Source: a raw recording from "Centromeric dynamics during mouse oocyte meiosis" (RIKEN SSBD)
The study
A collection of confocal time-lapses on SUMO, PIAS SUMO ligases, Sgo2 and PP2A at centromeres, and on centromeric cohesion, in mouse oocytes going through meiosis.

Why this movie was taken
It is one recording of many. The oocyte expresses mNeonGreen-CENP-C (green; CENP-C is a centromere protein) and H2B-mCherry (magenta, chromosomes). Other oocytes in the collection express CENP-C fused to PIAS1 or to its dominant-negative form, so this one is probably a comparison without the ligase, though the record does not say so. One fluorescence panel, no transmitted light. Each frame is a maximum projection of 10 planes 2.7 µm apart, so depth is lost and objects at different heights can overlap. The field is 30 µm (0.068 µm per pixel). There are 41 frames about 20.1 min apart, 0 to 802.2 min; 20 are missing and black, so events may fall in gaps. The meiotic stage at the first frame is not recorded, and no treatment time is given. Jumps of the whole field are probably re-centring. Images are smoothed, gamma 0.8, with fixed contrast per channel; bleaching is uncorrected, so fading green is not necessarily loss of protein.

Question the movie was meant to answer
How do the chromosomes and the CENP-C signal behave over time in this oocyte? The recording was not chosen for what it shows and may be uneventful.

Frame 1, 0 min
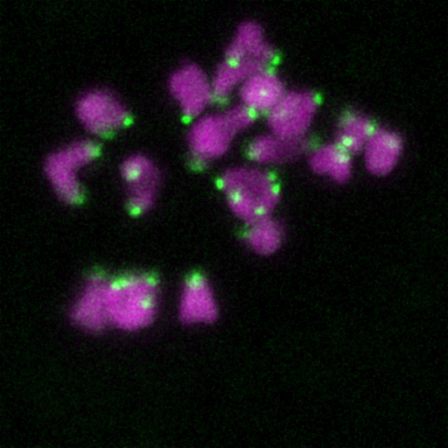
This mouse oocyte is probably in early prometaphase I, with its chromosomes condensed and individually recognisable but not yet aligned. H2B-mCherry marks the chromatin, and mNeonGreen-CENP-C marks the centromeres, where CENP-C links centromeric chromatin to the kinetochore that microtubules grip.

A mouse oocyte enters meiosis I with 20 bivalents, each a pair of homologous chromosomes held by crossovers and by cohesin along the arms. Mouse centromeres lie near chromosome ends, so a bivalent should carry CENP-C at two opposite ends. The bent chromosome at the edge of the group fits this, with a CENP-C focus at each tip, as does the compact one beside it. Normally the spindle aligns bivalents, separase cuts arm cohesin, and homologues part, while Sgo2 and PP2A protect centromeric cohesin so sister chromatids stay joined until meiosis II. The recording can show whether alignment and separation occur and whether CENP-C stays at centromeres; cohesin, Sgo2 and SUMO are unlabelled.

The chromosomes form a loose, irregular arc rather than a plate, and several turn their CENP-C ends toward its interior. That may reflect early contacts with an unseen microtubule mass, though the projection hides depth and prevents a reliable chromosome count.

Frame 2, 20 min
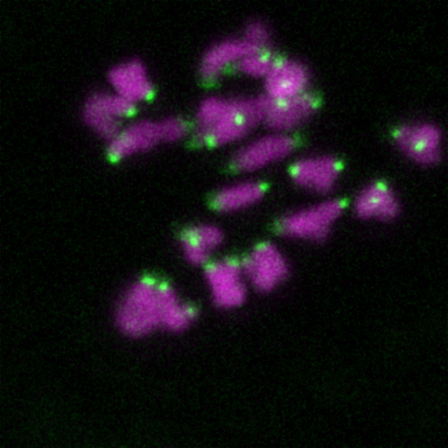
The oocyte is building a bipolar arrangement in prometaphase I, and its bivalents are beginning to share an orientation. About five elongated bivalents now lie nearly parallel, each with CENP-C at opposite ends. In the first frame their axes pointed in many directions. A common axis suggests that the unseen spindle has organised along it and that microtubules are gripping the two homologous centromeres from opposite sides. Crossovers and arm cohesin would resist that pull, so the bivalent stretches, although end-on attachment cannot be confirmed here.

Attachment is probably uneven. Bivalents along the upper-left and lower edges keep their CENP-C facing inward and their arms outward, which strengthens the idea of a central microtubule mass. In other mouse oocytes, chromosomes gather around the early spindle this way before aligning. There is still no compact plate, and no homologues have clearly separated. The 20 min gap prevents individual bivalents from being followed reliably, but CENP-C remains concentrated at chromosome ends.

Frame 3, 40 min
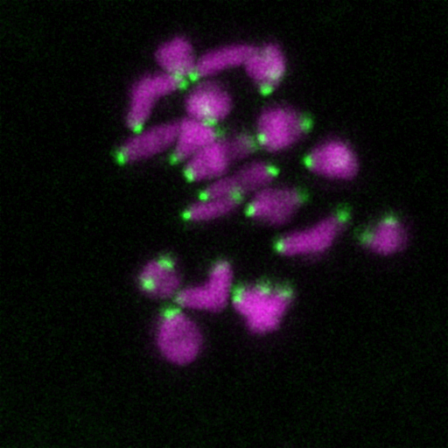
The oocyte remains in prometaphase I, with a core of probably bi-oriented bivalents holding its arrangement while the surrounding ones have yet to join. Four neighbouring bivalents keep nearly the same order and shared axis as at 20 min, each with CENP-C at opposite ends, so they are probably the same four. Two of them now lie almost side by side. Their end-to-end CENP-C spacing, roughly 3.5 to 5 µm, is largely unchanged, with perhaps a small gain in the broadest one. That fits opposing microtubule pulls balanced by intact arm cohesion, rather than homologues coming apart, although tilt in the projection could hide modest stretch.

The outer bivalents reorient without aligning. Several above and below the core still point CENP-C inward with their arms outward, and one below is bent into an L. They may be held at the spindle surface by lateral or one-sided attachments, but microtubules are unlabelled. No compact plate has formed.

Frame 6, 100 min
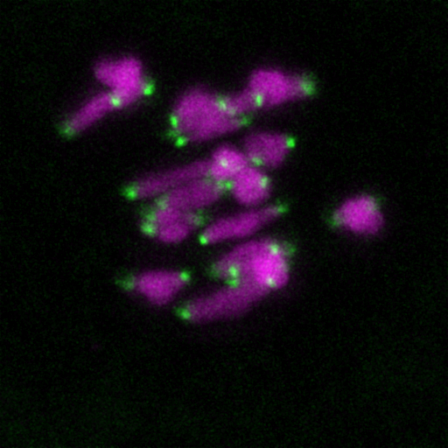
Bi-orientation has spread to most of the oocyte's bivalents during late prometaphase I, though congression is incomplete. Outer bivalents that pointed all their CENP-C inward at 40 min have largely lost that arrangement. Those above and below the core now mostly carry CENP-C at opposite ends along the shared axis. Microtubules from the second pole have probably captured the free homologous kinetochores, converting one-sided or lateral attachments, but the 60 min gap hides the steps.

The bivalents stack into a loose band across that axis, staggered rather than forming a tight plate. One slender bivalent spans about 5.7 µm between its CENP-C foci, against about 5 µm for similar ones earlier. That suggests stronger tension, although it may be another bivalent or less tilted. Chromatin still bridges the clear CENP-C pairs, so homologues have not visibly separated.

The stragglers lag in two different ways. A compact bivalent lies about 8 µm out along the shared axis, so it is probably near one pole. A pair instead sits at the band's end, about 8 µm to the side of the axis and 5 µm toward the other pole, as bivalents on the spindle's outer surface would. The compact one's CENP-C foci are only about 2.7 µm apart, which fits low tension or tilt.

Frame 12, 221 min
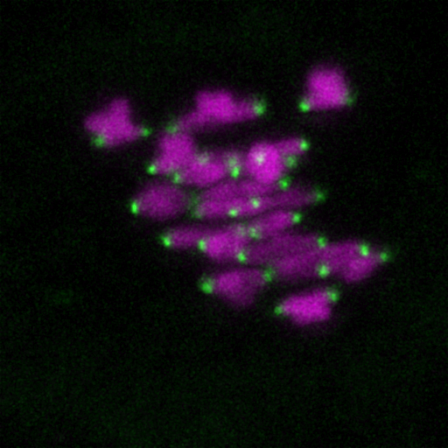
The oocyte is still in prometaphase I two hours on, holding most bivalents bi-oriented without settling them into a tight plate. Nearly all axes in the band are now parallel, with CENP-C at opposite ends, yet neighbours sit at different positions along that axis. The chromosomes' spread along it was about 15 µm at 160 min and is about 19 µm now, so bivalents are probably still shifting along the spindle as their opposing pulls fluctuate. Chromatin joins the CENP-C pairs that can be matched, so there is no sign of homologue separation, and arm cohesion has presumably held.

The slender member of the outlying pair had left its partner by 160 min, probably joining the band. Its partner and the compact bivalent on the other side have stayed outside. Both carry CENP-C foci only about 3 µm apart, with chromatin bulging away from the band. This fits weakly stretched bivalents near the spindle's surface or poles, though tilt could shorten them. In other mouse oocytes a few misaligned chromosomes provoke only a weak checkpoint response and need not block division (PMC3898714), so these two stragglers alone would not explain the long prometaphase; checkpoint activity is not reported here.

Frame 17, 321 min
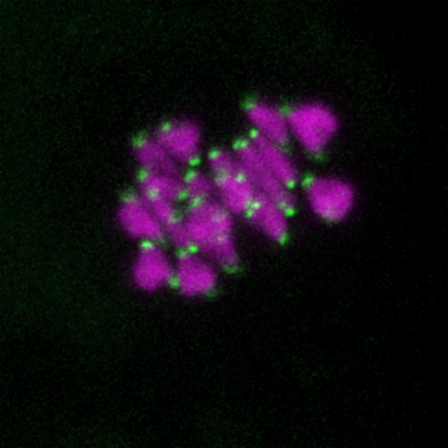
The oocyte has gathered its bivalents into a tighter band, moving from late prometaphase toward metaphase I, with no sign of anaphase. Spread along the shared axis fell from about 19 µm at 221 min to about 13 µm at 281 min and stays near 13 µm now, as the stragglers drew in. Congression was not one-way: around 241-261 min one or two bivalents bulged far toward one pole, then came mostly back by 281 min, as expected if opposing pulls were rebalancing. Several peripheral bivalents remain short and rounded, with chromatin bulging outward, probably at the spindle surface.

The chromosomes have probably also approached the cortex, as a meiosis I spindle does before an asymmetric division. The faint CENP-C haze of the cytoplasm filled the field at 221 min, but now ends only about 5 µm beyond the nearest chromosomes. The common axis has meanwhile turned by about 60°, some 45° of it since 281 min, with the bivalents keeping their parallel order. The spindle has probably turned as a unit, although rolling of the whole oocyte would look the same. The cleft now dividing the band runs along the bivalent axes, and CENP-C still marks both polar faces of each half, so these are two parts of a plate rather than separating homologues.

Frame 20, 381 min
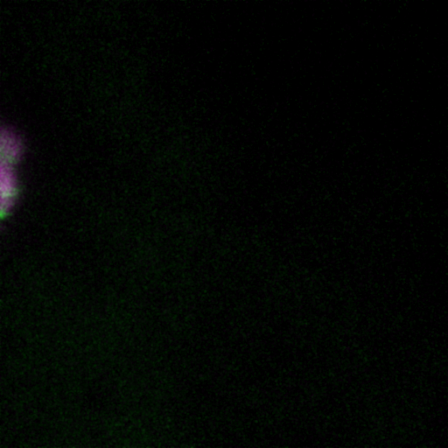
Until 361 min the oocyte was still holding its bivalents between prometaphase and metaphase I, with no sign of anaphase. The matchable CENP-C pairs were still joined by chromatin, and the cleft seen at 321 min had largely closed. This supports the reading that it divided parts of one plate rather than separating homologues. Alignment loosened again, with the spread along the axis back up from about 13 to 15 µm, because one bivalent now sat beyond the band toward one pole and a short, rounded one lay nearly 6 µm toward the other. Opposing pulls were probably still rebalancing.

At 381 min only a sliver of the chromosome group remains in view, with CENP-C overlapping and edging its chromatin. Its border has shifted by more than 20 µm in 20 min, and the margin of the cytoplasm's CENP-C haze has swept 12-17 µm the same way. Most of the shift is therefore movement of the whole oocyte or the field rather than spindle migration, though the remainder could be movement inside the oocyte. Most chromosomes are hidden, so anaphase onset can be neither shown nor excluded, and their disappearance says nothing about CENP-C loss.

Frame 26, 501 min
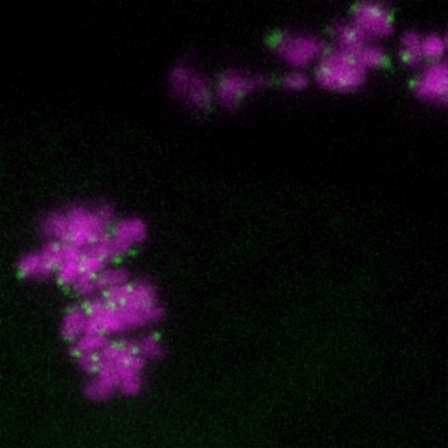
The oocyte has probably passed through anaphase I between 361 min, when its bivalents were last clearly joined, and 441 min. Two chromosome groups are now visible more than 20 µm apart, plausibly the homologues sorted between oocyte and first polar body. The larger group at 441 min carried about half the H2B signal of the whole set at 361 min, as one set of homologues should, although clumping lowers a projected signal. Separation itself fell in the hidden period, so a neighbouring oocyte's chromosomes remain a less likely alternative.

The larger group was a tight oval at 441 min, as chromosomes clumped after anaphase would be. By 461 min it had loosened into a longer band with arms projecting, and it stays loose now. Other mouse oocytes clump and partly decondense between the divisions, then individualise their chromosomes about 80 min after anaphase I onset, as prometaphase II begins (PMC6680117). The chromosomes never spread into a nucleus here, so this oocyte is probably in prometaphase II.

The second group is scattered, and one isolated chromosome carries CENP-C at only one end. This fits a dyad, whose sister centromeres stay paired, rather than a bivalent. Protected centromeric cohesin would keep them so. Distinct CENP-C foci persist in both groups, so centromeres retain CENP-C. Cytoplasmic CENP-C haze surrounds the larger group and ends before the other, so the larger one is probably the set kept in the oocyte.

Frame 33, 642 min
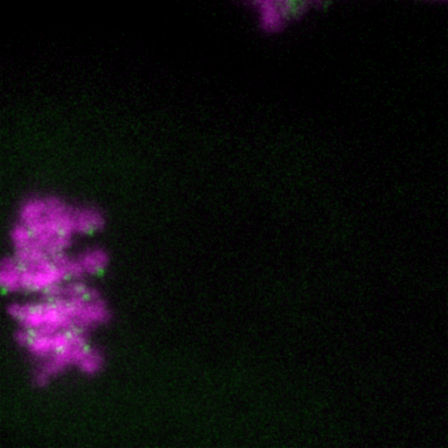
The oocyte has probably reached late prometaphase II or an uneven metaphase II, reorganising its chromosomes without settling them into a clean plate. At least 200 min have passed since anaphase I. In other mouse oocytes congression in meiosis II takes about 70 min and ends some 2.5 h after anaphase I begins (PMC6680117), so either alignment is slow here or this loose arrangement is already the metaphase one. The larger group sorted into roughly parallel tiers by 562 min. The two outermost tiers carried most of their CENP-C on the inner edge, with arms pointing outward, as if microtubules lay between them. By 642 min the tiers had closed into a denser band about 13 µm long, but chromosomes still protrude, and CENP-C is scattered rather than gathered along a midline.

Several CENP-C foci form pairs only about 0.5-0.7 µm apart, and the clearest protruding chromosomes show CENP-C at one end. Both fit dyads with sister centromeres still held by protected cohesin, though overlap could create false pairs. The spacing is below the 1.6 µm reached in other oocytes by the end of prometaphase II (PMC6680117), which fits weak tension or tilt.

Faint CENP-C haze surrounds this group and fades toward the other, consistent with it being the set kept in the oocyte. The other group has mostly left view, so its fate is unknown. No anaphase II is visible; mouse oocytes normally arrest at metaphase II.

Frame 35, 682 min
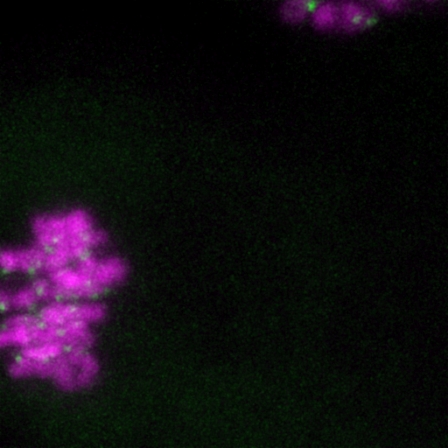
The oocyte is in late prometaphase II or an uneven metaphase II, its dyads shifting along the unseen spindle without settling into a plate. At 662 min a row of CENP-C foci lined the inner side of the outermost tier, with arms outward, consistent with dyads lying around a spindle whose microtubules run inside. By 682 min that row has broken up and several chromosomes protrude both ways along the tiers. The group remains about 12 µm long and at least 8 µm wide, partly out of view. These repeated shifts probably reflect unbalanced or changing kinetochore attachments, though turning of the spindle in depth would also rearrange the projected foci.

A cleft crosses the group, but it was already partly present at 642 min and has not steadily widened. CENP-C lies along it rather than leading two sets outward, which argues against anaphase II.

More of the other group is visible, as dimmer, rounded chromosomes that keep CENP-C foci. They have therefore stayed condensed rather than forming a nucleus. They lie beyond the edge of the cytoplasmic CENP-C haze, as chromosomes of the polar body would.

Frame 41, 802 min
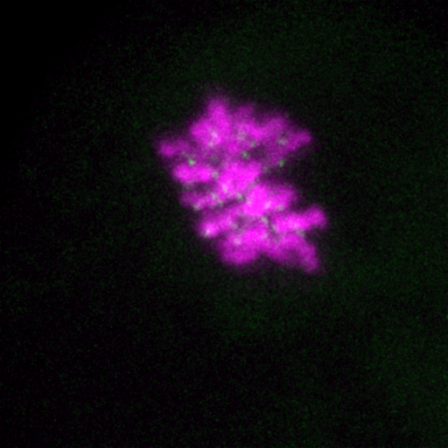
The oocyte is most likely arrested with an uneven metaphase II arrangement, or still failing to leave prometaphase II, and shows no sign of anaphase II. At least 6 h have passed since anaphase I, and other mouse oocytes reach metaphase II in about 2.5 h (PMC6680117). Its retained chromosomes, now wholly in view, form one group about 14 µm long and 8 µm wide, or 10 µm with the protruding arms. Several roughly parallel tiers run across it, and arms project on all sides. The gaps between tiers are short and interrupted by chromatin, so the 682 min cleft has not become two separating sets.

CENP-C lies mostly inside the group, with foci along the inner side of the end tier. Microtubules probably hold the centromeres inward while the arms are excluded, but no single midline has formed. Condensed chromosomes without segregation fit the cytostatic arrest known from other mouse oocytes. The loose alignment might reflect unstable attachments or an oblique view of the spindle.

CENP-C foci remain at centromeres but the brightest stand about half as far above their surroundings as at 361 min. The cytoplasmic haze has not faded with them, so bleaching alone is an incomplete explanation, but splitting of sister centromeres, depth and overlap prevent reading this as protein loss. The presumed polar-body set is out of view.

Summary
In meiosis I, microtubules pull each bivalent's homologous centromeres apart while arm cohesin resists. CENP-C reports this geometry by marking opposite bivalent ends. The oocyte began with condensed, scattered bivalents, probably in early prometaphase I (0 min). A core probably bi-oriented by 20-40 min and most bivalents by 100 min, apparently as inward-facing centromeres were captured from both poles. Congression was slow and partly reversible. A tighter band formed by 281-321 min, turned as a unit while probably nearing the cortex, and still had chromatin joining its matchable CENP-C pairs at 361 min. Anaphase I probably fell between then and 441 min, when two chromosome groups were seen, the larger with about half the earlier H2B signal. The retained group loosened by 461 min without forming a nucleus, as expected on direct entry into meiosis II. From 562 to 802 min its presumed dyads kept rearranging in tiers without a clean plate or anaphase II. Given the hours elapsed, this fits an uneven metaphase II arrest better than ordinary prometaphase II. Spindle, cohesin and Sgo2 were not labelled.

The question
The movie answers partly. Chromosome behaviour in meiosis I is clear: bivalents scattered at 0 min, were mostly bi-oriented at 100 min, and formed a band with CENP-C toward both poles at 321 min. Homologue separation is inferred from the frames at 361 and 441 min, because the chromosomes were mostly out of view between them. The halved H2B signal and a second group lying beyond the edge of the oocyte's cytoplasm support it, though a neighbouring oocyte's chromosomes cannot be fully excluded. CENP-C stays in centromeric foci throughout, shifting from the ends of bivalents to mostly inside the meiosis II group (642, 802 min). The foci dim, but protein loss is not shown. One oocyte cannot show any effect of the ligase.

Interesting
1. Bivalents lagged near the band's edge, and one or two moved poleward and back around 241-261 min, while two still sat outside at 361 min, toward opposite poles. The oocyte may tolerate imperfect alignment before anaphase, in line with the weak checkpoint response to a few misaligned chromosomes in other mouse oocytes (PMC3898714). The stragglers are clear, but their attachment state and alignment at anaphase onset are guesses. Tubulin and Mad2 reporters with faster imaging would test it.

2. The bivalent axes turned together by about 60° from 221 to 321 min, mostly after 281 min, as the edge of the cytoplasm came within about 5 µm of the chromosomes. Perhaps the spindle reoriented on reaching the cortex. I am fairly sure the group turned, but not that the spindle did so within the oocyte. Transmitted light with labelled microtubules and cortex would decide.

3. CENP-C foci faded by about a third from 0 to 361 min, then by another third by 441-501 min, across the presumed division, while H2B brightened and the cytoplasmic haze did not fade. Three other oocytes with the same fusion, none seen to divide in the frames checked, lost about a quarter or less over most of their recordings. The second drop therefore looks tied to the division more than to steady bleaching. One meiosis I focus may combine two sister centromeres that later resolve 0.5-0.7 µm apart, so each carries about half the signal; a change in depth or true CENP-C loss remains possible. Confidence is moderate to low. CENP-C staining in stage-matched, unimaged oocytes would separate these.

